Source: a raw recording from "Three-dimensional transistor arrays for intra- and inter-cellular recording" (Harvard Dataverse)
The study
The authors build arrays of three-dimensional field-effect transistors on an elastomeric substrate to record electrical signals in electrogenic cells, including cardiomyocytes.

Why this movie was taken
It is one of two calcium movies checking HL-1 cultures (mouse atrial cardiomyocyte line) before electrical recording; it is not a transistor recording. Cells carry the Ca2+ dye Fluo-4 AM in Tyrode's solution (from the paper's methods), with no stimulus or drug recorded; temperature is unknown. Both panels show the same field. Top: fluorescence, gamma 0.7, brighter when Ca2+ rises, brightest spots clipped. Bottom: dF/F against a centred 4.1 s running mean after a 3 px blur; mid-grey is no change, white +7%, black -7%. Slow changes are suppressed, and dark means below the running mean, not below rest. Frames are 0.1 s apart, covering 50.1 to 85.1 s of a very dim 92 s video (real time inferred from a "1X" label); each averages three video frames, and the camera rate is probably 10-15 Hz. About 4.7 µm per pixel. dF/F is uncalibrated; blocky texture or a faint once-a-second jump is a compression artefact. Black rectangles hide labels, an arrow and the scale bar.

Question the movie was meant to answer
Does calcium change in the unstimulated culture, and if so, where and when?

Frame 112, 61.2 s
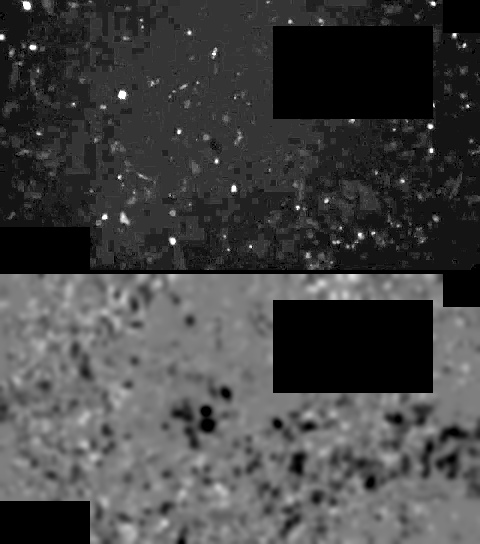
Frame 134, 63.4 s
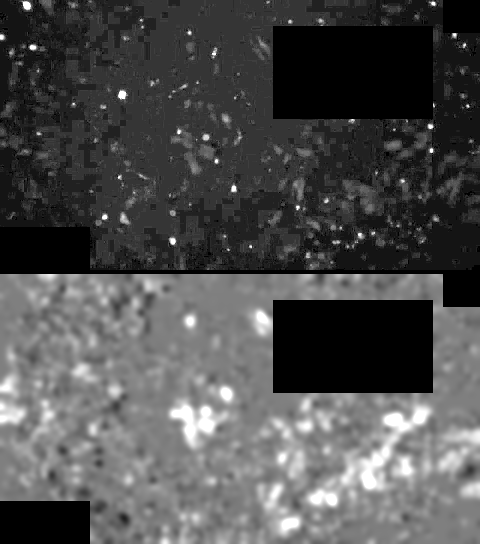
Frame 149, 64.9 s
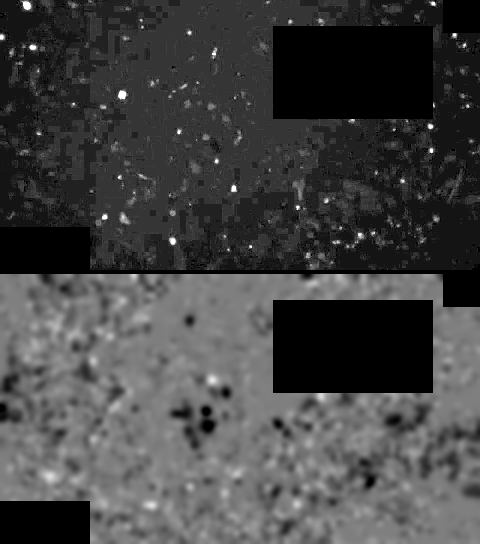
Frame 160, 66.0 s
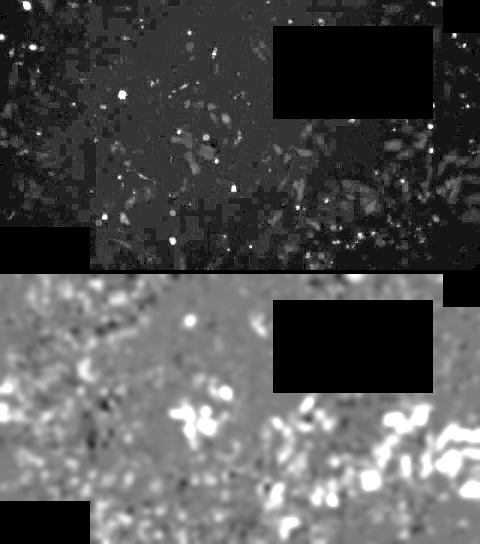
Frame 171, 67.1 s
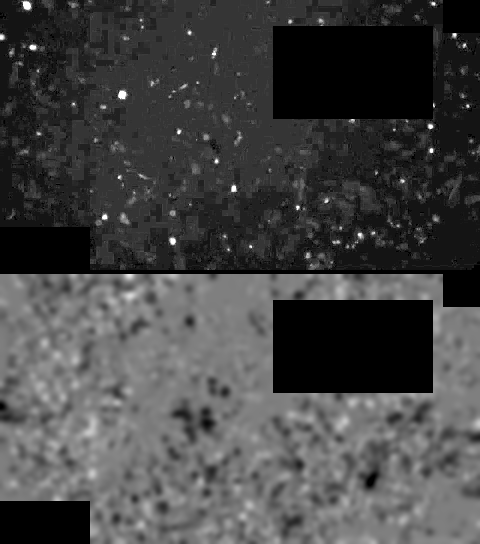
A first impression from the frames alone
The far left fails to fire twice, and both times it leads the next beat. Seen: upper-left beats at 61.3 and 73.2 s reach the centre and right, but the far left shows no rise (dark at 74.1-74.2 s). It then leads at 62.8 and 74.8 s, 1.5 and 1.6 s later, while the centre and right are still dark (63.0, 75.1 s). It had last fired about 2.8-2.9 s before each lead, and it led again 2.6 s after 62.8 s. Known: refractory tissue can block a short-coupled wave, and block followed by excitation from the blocked side can come from re-entry or from an undisturbed local pacemaker. Inference: either a left pacemaker with a cycle near 2.6-3 s keeps its timing because the blocked wave did not reset it (parasystole-like entrance block), or the wave returns by a path outside the field. Against a fixed left pacemaker, the far left waited about 3.25 s before the right-led beat at 77.55 s. Two events only.

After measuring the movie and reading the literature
Skipped heart-cell patch starts the next beat
In a dish of beating mouse heart cells, the patch at the left edge failed to respond to 2 of 16 beats and then started the next beat both times, which may mean that a slower local pacemaker kept its own time, although the cause was not tested.

What cannot be tested comes first: there is no voltage, no stimulus, no view beyond the left edge and only 35 of 92 s. Mechanism is therefore inferred.

What is seen. The HL-1 sheet beats slowly from three places: 8 beats led by the right, 5 by the upper left, 3 by the left edge. The far left took part in 14 of 16 beats and missed 2, at 61.45 and 73.34 s, while upper-left spots, centre and right fired. Its rise was 0.3 and -0.1 units against 8.4-11.5 elsewhere; a matched filter finds no delayed transient above about a fifth of normal, and pixels kept updating. After 2 of 2 misses the next wave entered from the very left edge. The first reader's observation stands.

Why the miss? Arriving too early is the likeliest reason, with moderate support. Timed at a spot on the upper-left route, the 2 failing waves are the 2 earliest of 12 (1.35 s after the left last fired; p=0.015). Timed at the centre they rank only 3rd and 4th (p=0.14), and among the 5 upper-left waves p=0.10. Both failures came from the upper left (2 of 5, against 0 of 8 right-led), so direction may matter too. Before the second failure the delay to the left grew 0.16, 0.20, 0.23 s while the delay to the centre stayed flat, at every threshold tried. That is one run, smaller than a frame, and the first failure had no such run.

Why the lead? A slow pacemaker at or beyond the left edge is my preferred reading, at about even odds combined with early-arrival block. Post-block leads came 2.83 and 2.95 s after the left last fired. The only left-to-left interval without block was 2.66 s. A full reset would predict about 4.2 s. Against a steady clock, the left waited 3.20 and 2.92 s on other occasions and did not lead. Block is not required: 1 of 3 left leads, at 65.42 s, had none before it. The left follows most incoming waves, so this is not protected parasystole. Re-entry outside the field remains possible, although return times differ (about 1.5-1.6 s against 2.5 s).

Repeat. In 1 of 1 other movie a region also fails while its neighbour beats, but at couplings up to 3.99 s, so early arrival does not explain it, and the failed region does not clearly lead afterwards.

Known work. The nearest opened paper is PMC4452796: leading sites shift within spontaneous monolayers. HL-1 block and re-entry (PMC6004038) and refractory block with resetting (PMC12900431) are also published. The archive record does not mention this, and the paper could not be opened. It is a clean, small example of familiar behaviour.

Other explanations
(a) Return by a path outside the field (re-entry), about 25%. For: each of 2 blocks was followed by entry from the blocked side, and HL-1 cells re-enter. Against: upper-left-to-left return about 1.5-1.6 s after the 2 blocks but 2.5 s before the 65.42 s lead; nothing active in the field for over 1 s; not sustained. The border is unseen.
(b) Unrelated waves entering from the left by chance, about 20%. For: 3 of 3 left leads come from the very edge. Against: 2 of the 3 follow the only 2 blocks (chance about 3/105), but the long silence after a block itself makes a lead likelier.
(c) Direction-dependent block (poor upper-left-to-left coupling) instead of early arrival, about 25% as the cause of block. For: 2 of 5 against 0 of 8. Against: the other 3 upper-left waves, all later, got through. Both may act.
(d) Triggered rebound from the blocked wave, about 3%: the 65.42 s lead had no block; voltage is invisible.
(e) Artefact, about 2%: fluorescence panel agrees, pixels update, filter recovers 14 of 14 other beats.
(f) Electrical firing without calcium release, under 10%; the dye cannot exclude it.

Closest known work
Nearest opened: PMC4452796, spontaneous neonatal rat monolayers with fluo-4, several initiation sites taking over within one recording. Same: spontaneous shift of the leading site in calcium maps. Differs: rat ventricle; no block-then-lead sequence in the passages read. Left as new: only that here, in 2 of 2 cases, the takeover site had just failed to follow a wave.
PMC9541716 (opened): another region takes over when the primary pacemaker slows; no entrance block in the passages read.
PMC12900431 (opened): phase resetting, refractory block, modulated parasystole in hiPSC spheroids and Holter records; same logic, not a two-site monolayer.
PMC6004038 (opened): HL1-6 re-entry round functional block lines, 2.7 Hz; supports rival (a) but sustained and much faster.
PMC3938655 (opened): HL-1 clones conduct at 4-41 mm/s and block under gap-junction uncoupling; slow, fragile conduction is ordinary.
PMC8178324, PMC7733572: not opened, search results only.

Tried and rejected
Hidden delayed FL transient above about 20%: none. Frozen codec: no. Running-mean artefact: no, fluorescence agrees. Fixed left clock: rejected by the 3.20 s wait. Protected parasystole: FL follows 10 of 12 incoming waves. Block necessary for a left lead: rejected by 65.42 s. My earlier chance figure of 1 in 105 for the two shortest couplings was withdrawn: it used predicted arrival times and counted left-led beats; a check replaces it. Onset maps too noisy at left. Apparent FL onsets in block windows (61.65, 73.97 s) are fits without amplitude. Video 2 cluster 0 is a 1 s compression pulse.
Could processing have made it? Running-mean dF/F, no: same in the other panel. Averaging three video frames limits timing to about 0.1 s and could distort the small delay growth, not a missing beat. The 35 s excerpt limits the count to 2. The field edge hides the left source.

